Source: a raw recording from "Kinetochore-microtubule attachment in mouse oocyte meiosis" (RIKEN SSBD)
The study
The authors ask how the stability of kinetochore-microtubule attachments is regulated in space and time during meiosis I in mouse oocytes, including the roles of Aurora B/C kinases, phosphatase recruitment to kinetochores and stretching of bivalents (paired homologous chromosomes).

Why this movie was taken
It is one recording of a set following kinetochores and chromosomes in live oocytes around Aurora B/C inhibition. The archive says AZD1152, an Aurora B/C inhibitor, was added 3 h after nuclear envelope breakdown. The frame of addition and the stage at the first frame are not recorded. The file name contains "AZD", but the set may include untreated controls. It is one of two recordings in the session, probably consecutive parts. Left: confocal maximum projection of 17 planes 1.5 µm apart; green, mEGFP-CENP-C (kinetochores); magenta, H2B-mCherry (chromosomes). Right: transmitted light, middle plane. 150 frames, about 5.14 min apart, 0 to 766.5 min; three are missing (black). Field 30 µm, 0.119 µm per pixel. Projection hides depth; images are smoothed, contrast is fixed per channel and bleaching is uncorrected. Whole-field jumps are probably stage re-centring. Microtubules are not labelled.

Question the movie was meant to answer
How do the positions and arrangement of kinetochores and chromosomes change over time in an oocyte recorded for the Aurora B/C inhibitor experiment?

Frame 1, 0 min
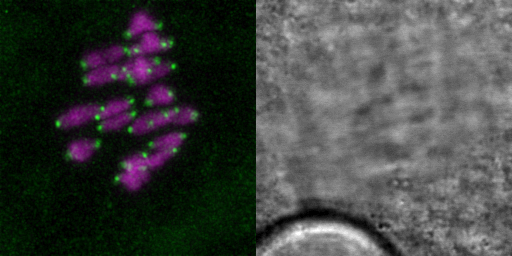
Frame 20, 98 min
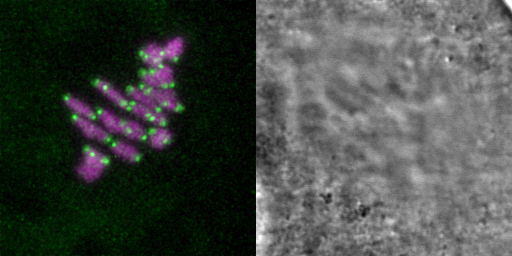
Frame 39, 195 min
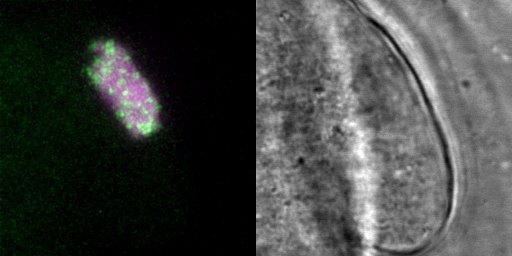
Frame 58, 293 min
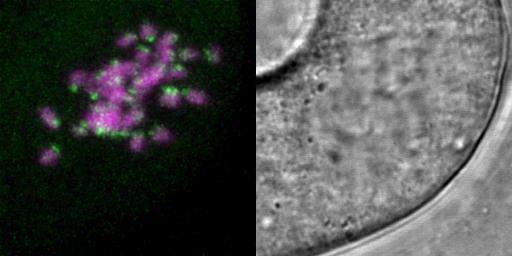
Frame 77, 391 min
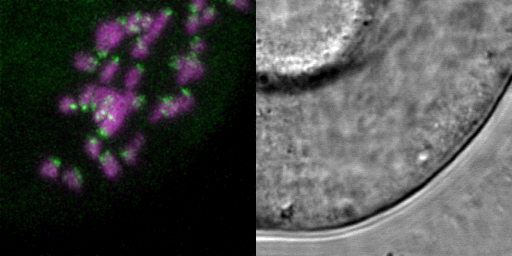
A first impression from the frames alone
Spindle axis parallel to the cortex before anaphase, perpendicular at 175 min, chromatin parallel again after recoil. Seen: at 129-149 min the bivalents' long axes run roughly parallel to the nearby cortex, with one edge of the plate about 5 µm from it. By 175 min the anaphase dumbbell points roughly perpendicular to the cortex, with one end overlapping the lobe. By 195 min the recoiled mass lies parallel to the lobe base. Known: the mouse meiosis I spindle usually meets the cortex end-on, whereas the meiosis II spindle lies parallel and rotates during anaphase. Inference: the spindle may have entered anaphase I misoriented and rotated late, so the furrow met chromatin across its waist. This is a possible cause of failed cytokinesis separate from loss of Aurora B/C at the midzone. The nearest cortex may lie above or below the imaged plane.

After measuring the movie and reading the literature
Sideways spindle turns end-on before failed oocyte division
In one mouse egg cell the chromosomes, seen in projection, began to separate along an axis lying roughly parallel to the visible cell edge and about 15 minutes later pointed end-on into a bulge that was then taken back; of the two sister recordings that show division, one divided from a similar sideways start and one failed from a near end-on start, so starting direction did not predict failure in these three cells.

First, what went against the idea. The proposal that misorientation explains the failed division does not sort the three anaphases available. The main oocyte started sideways and failed. L3 started 12-13 degrees from the visible cortex and made a lasting polar body with a compact plate left in the egg. L12 started at 72-78 degrees, made a large protrusion and lost it, with chromosomes together in one cell. Treatment of each is unrecorded, so L3 may be a control. The 3D test, tubulin and a treated-control comparison cannot be run here.

The observation itself holds in the image plane, in one oocyte. In frames 25-31 the bivalents lie 4-21 degrees from the tangent of the visible cortex, with the plate edge 3-5 µm from it. The fluorescence axis is imprecise, about +/-20 to 55 degrees until frame 31. The transmitted-light image, a single plane, gives 6-22 degrees in 6 of 7 frames; the seventh is uninformative. Hand-picked kinetochore pairs agree. Stretching begins about frame 32. By frames 34-35 chromatin is 76-90 degrees to the lobe base, and 21 degrees by frame 39, after shortening from 22 to about 12 µm. The lobe is gone by frame 44.

Projection could have exaggerated the change. The cortical arc has a radius of 23-26 µm here against 36-42 µm in some later frames, so the plane may lie far from the equator and the nearest membrane above or below. Plate bivalents are foreshortened, and a lone bivalent strongly so. A sideways or oblique spindle is likely, but not a measured 3D angle. Some of the turning is probably rolling of the whole oocyte.

Both halves are in print. Untreated oocytes with non-perpendicular cortical spindles can anchor one pole after anaphase onset, protrude and divide asymmetrically (PMC6168559). Polar bodies that start and then retract are reported with disrupted Aurora B/C, and likened there to AZD1152 and ZM447439 (PMC3937256). The source paper's text was not available; its abstract mentions neither.

The best account, inferred and not tested, is an ordinary oblique start followed by an Aurora B/C-type cytokinesis failure. What remains new is only the coincidence in one cell. Original z-stacks with tubulin, showing that starting angle predicts failure among treated oocytes, would change this view.

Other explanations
1. Misorientation caused or contributed to the failure, apart from Aurora B/C (about 8%). For: the sequence in 1 oocyte. Against: L3 divides from a similar projected angle, L12 fails from a near end-on one; untreated non-perpendicular spindles furrow or turn and divide (PMC6168559). It is not excluded as a contributor under drug.
2. Projection or depth: the spindle was substantially oblique or already facing nearer cortex above or below (about 20%). For: small arc radius, foreshortened plate bivalents and a strongly foreshortened lone bivalent. Against: a fully end-on spindle would need steep tilt, and plate bivalents still project to 5-5.8 µm; fibres in the single transmitted plane run the same way in 6 of 7 frames.
3. Whole-oocyte rolling alone (about 2%). For: continuous turning with a moving droplet. Against: a rigid in-plane roll cannot change the axis-to-cortex angle; rolling about an in-plane axis could alter the projected one.

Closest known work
Nearest: PMC6168559 (opened). Same: untreated mouse meiosis I oocytes with cortical non-perpendicular spindles at anaphase onset (midzone 7.1 µm from cortex); if one pole anchors after onset, protrusion and asymmetric division follow (Fig. 8f by its caption, n = 13), otherwise near-symmetric cleavage (Fig. 8d). It also cites an earlier report of a parallel spindle rotating 90 degrees after anaphase, and says oocytes with disrupted Aurora B/C protrude but fail to furrow. Differs: no AZD1152.
PMC3937256 (passages opened). Same: dominant-negative AURKC oocytes begin to extrude, fail cytokinesis and retract polar bodies, likened to ZM447439 and AZD1152. Differs: no spindle angle in the passages read.
PMC3179692 (passages): parallel spindle, unilateral furrow and protrusion produce rotation; meiosis II.
PMC8448345 (passages): rotation of the parallel metaphase II spindle.
PMC7341875 (passages): no test of parallel starts in the passages read.
Left as new: only the coincidence of the two known events in one oocyte from an AZD1152 set.

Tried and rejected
Automatic pairing of all kinetochores 2.5-6.5 µm apart mixed neighbouring bivalents and followed the plate, so it was rejected; it disagrees with the reading and is reported. The whole-chromatin principal axis before anaphase follows the plate and was not used. Automatic cortex fits failed for L12 frame 32 and main frame 145; L12 and L3 cortex points and the lobe base were read by hand, perhaps 10 degrees of error. Transmitted-light axes for main frames 22, 23 and 27 disagree with fluorescence by 23-59 degrees. The first script failed on an import.

